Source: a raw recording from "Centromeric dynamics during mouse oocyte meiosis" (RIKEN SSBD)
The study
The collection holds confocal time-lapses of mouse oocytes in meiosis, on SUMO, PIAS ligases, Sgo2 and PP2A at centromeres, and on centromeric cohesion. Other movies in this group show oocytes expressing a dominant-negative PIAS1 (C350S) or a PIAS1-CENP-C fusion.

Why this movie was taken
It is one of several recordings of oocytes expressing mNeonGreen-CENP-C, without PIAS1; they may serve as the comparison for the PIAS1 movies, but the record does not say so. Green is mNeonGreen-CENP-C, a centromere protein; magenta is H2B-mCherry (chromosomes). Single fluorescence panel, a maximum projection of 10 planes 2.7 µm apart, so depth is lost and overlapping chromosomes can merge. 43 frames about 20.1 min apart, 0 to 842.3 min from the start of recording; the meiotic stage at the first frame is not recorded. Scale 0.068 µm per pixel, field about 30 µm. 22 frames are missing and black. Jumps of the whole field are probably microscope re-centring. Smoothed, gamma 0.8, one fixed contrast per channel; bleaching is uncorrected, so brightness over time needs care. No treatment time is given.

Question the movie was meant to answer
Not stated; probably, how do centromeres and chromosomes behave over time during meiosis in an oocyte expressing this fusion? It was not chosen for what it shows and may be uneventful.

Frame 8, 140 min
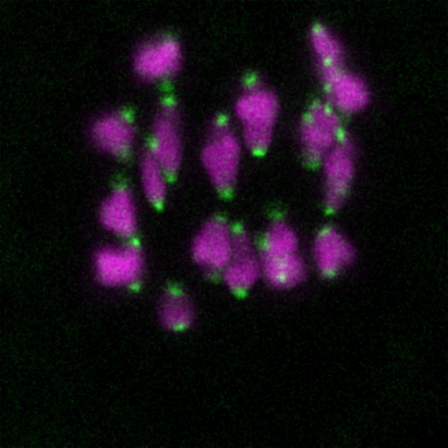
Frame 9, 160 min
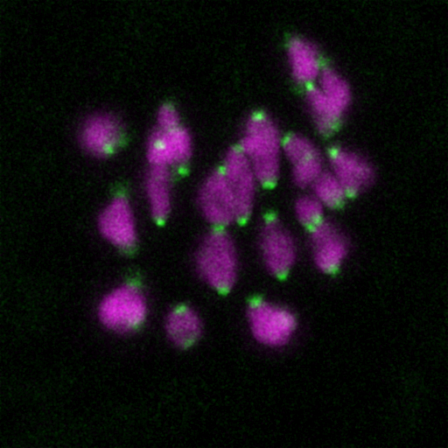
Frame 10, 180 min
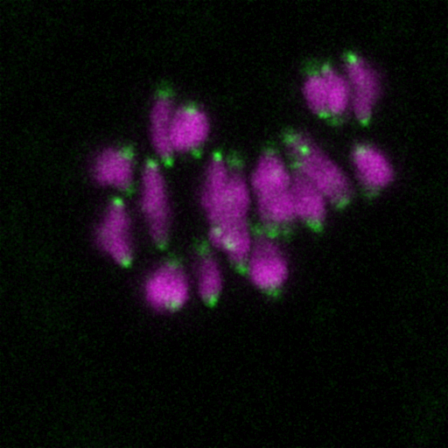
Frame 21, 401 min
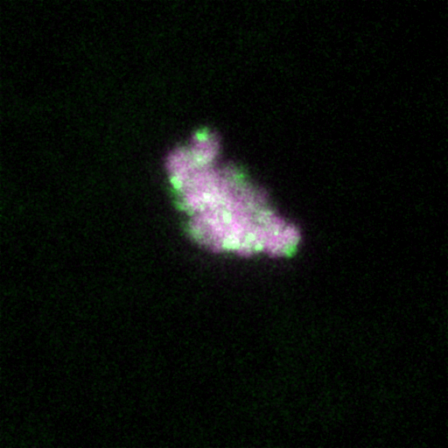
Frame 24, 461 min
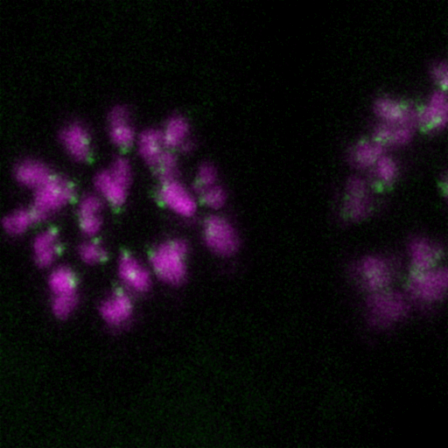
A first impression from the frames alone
MNeonGreen-CENP-C briefly spreads over all the chromatin around telophase I, then clears. Seen: at 180 min CENP-C is almost confined to foci. At 401 min the whole H2B mass also carries diffuse CENP-C, with foci still visible on it. By 461 min the chromatin is again nearly free of haze. My earlier notes put the rise at about sixfold relative to H2B and found a similar rise in a sibling, where the haze faded while the chromatin was still compact. Overlap should raise both markers together, so packing alone explains it poorly. Inference: non-centromeric chromatin becomes open to CENP-C for a short time at M-phase exit, perhaps because falling Cdk1 activity lowers its selectivity for centromeres or changes nucleosome access. An excess of expressed fusion may exaggerate the effect.

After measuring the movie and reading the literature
CENP-C fusion briefly coats chromosomes after meiosis I
In the two filmed mouse oocytes that completed the first meiotic division, an added, tagged centromere protein briefly covered the whole chromosome mass and then largely left it; what causes this, and whether the natural protein does the same, was not tested.

No free-mNeonGreen control, raw z-stack, endogenous stain or Cdk1 perturbation was available, so cause and physiological relevance are untested.

What is seen: in 2 of 2 oocytes that visibly completed anaphase I, expressed mNeonGreen-CENP-C covers the compact chromatin mass and then largely clears, with centromere foci still visible. In the main movie green/H2B away from foci is 0.13, 0.72 and 0.15 at 180, 401 and 461 min. Only one main frame shows it. L6 supplies the timing: low as sets separate (0.08), high for three frames (0.38-0.49), and 0.14 in the next frame while chromatin is still compact. The two CENP-C oocytes without visible anaphase show no second rise, though L9 has many missing frames.

Could processing make this? The maximum projection, smoothing and gamma could change the size of the effect. They are unlikely to make all of it: in main, green at equal H2B is 7-9 times that on a similarly compact later plate, and total green per set rises about 3.9-fold at near-constant H2B, which overlap in a maximum projection does not produce. Missing frames leave main bracketed only by 180 and 461 min.

Several measurements pull the other way. A compact mass late in L6 (frames 38-40) has 0.20-0.24, and at equal H2B frame 40 reaches 44% of the telophase value. Sister masses in one frame differ up to twofold. L6 frame 19 has low H2B, and masses in frames 21-22 touch the frame edge. Integrated focal green rises 1.5-1.8-fold, although peak contrast does not.

Haze is also high early in 4 of 4 CENP-C movies, which the first reader missed. That fits a kinase-dependent switch, with low Cdk1 permitting bulk binding. But nuclei before breakdown in L20 and L9 have low ratios, so low Cdk1 alone is not sufficient, and bleaching may explain part of the prometaphase decline. I therefore hold reversible bulk association of the fusion as likely in these two oocytes (0.85), kinase control as open (0.4), and the same for endogenous CENP-C as less likely than not (0.25).

PIAS1(dn) L31 shows no coating, and PIAS1-CENP-C L23 no clear one; both are weak controls.

The nearest paper opened, PMC13679647, films the same reporter, but the passages read describe kinetochores only. RepoMan recruitment at Cdk1 loss is the closest mechanism. What remains new is the transient coating by CENP-C, in two oocytes. The source paper was not read.

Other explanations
1. Packing/projection as whole cause, 0.06. Against: matched-H2B difference and total green per set in main; clearing while compact in L6. For: L6 f40 compact plate reaches 44% of the f20 value, so packing, depth or stage may contribute up to 2-3 fold in L6.
2. Depth, focus or gain, 0.05. Against: H2B per set near constant and peak focus contrast does not rise. For: sister masses differ up to 2-fold; L6 f19 H2B is low.
3. H2B-mCherry bleed-through, 0.01. Against: G/R changes 5-fold at near-constant H2B within one movie; L31 is about 0, on its own contrast.
4. Non-specific binding of mNeonGreen or of excess soluble protein to clustered chromosomes: not excluded, 0.15 (overlaps with the best explanation, differing on whether CENP-C sequence matters). L31 is only a weak control.
5. Change in chromatin (histone dephosphorylation, RepoMan-PP1) rather than in CENP-C: not excluded, compatible.
6. Real CENP-A/CENP-C loading at exit, 0.05. Against: bulk signal leaves again. For: integrated focal green per set rises 1.5-1.8-fold.

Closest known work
Nearest opened: PMC13679647 (passages): mNeonGreen-CENP-C mRNA in mouse oocytes, movies GVBD to metaphase II, with mNeonGreen alone as control. Same reporter and cell. The passages read report kinetochore localisation and rescue, not bulk chromatin at telophase I; Videos 7 and 8 could test it but were not viewable. Left as new: transient bulk-chromatin coating at the meiosis I-II transition, in 2 oocytes.
PMC4703885 (opened): RepoMan goes to bulk chromosomes when Cdk1 falls at anaphase; different protein, somatic cells, described as irreversible.
PMC3480639 (abstract only): Repo-Man on bulk chromatin in early anaphase.
PMC7475651 (passages): CENP-C contacts the nucleosome acidic patch; Cdk1 phosphorylation induces CENP-A nucleosome binding in chicken cells, citing Watanabe 2019 (PMC6891089, could not be opened). No bulk coating in these passages.
PMC10721191 (passages): ectopic CID recruits CENP-C in Drosophila oocyte prophase; different cause.
PMC3531500 (passages): CENP-C at centromeres through telophase II in fixed Drosophila male meiosis; no diffuse stage in passages read.

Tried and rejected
Raw ratios including foci were replaced by foci-excluded haze. The first focus-contrast measure gave infinite values and was discarded for a check. Cytoplasmic depletion could not be judged near the display floor. 'Only at telophase' rejected (early haze, 4 of 4). 'Foci gain nothing' narrowed: peak contrast no, integrated focal green yes. 'Low Cdk1 is sufficient' rejected by low ratios before breakdown in L20 and L9. 'PIAS movies prove specificity' rejected: L23 has nearly lost its fusion from chromosomes and lacks frames 23 and 25; L31 is another protein on its own contrast.

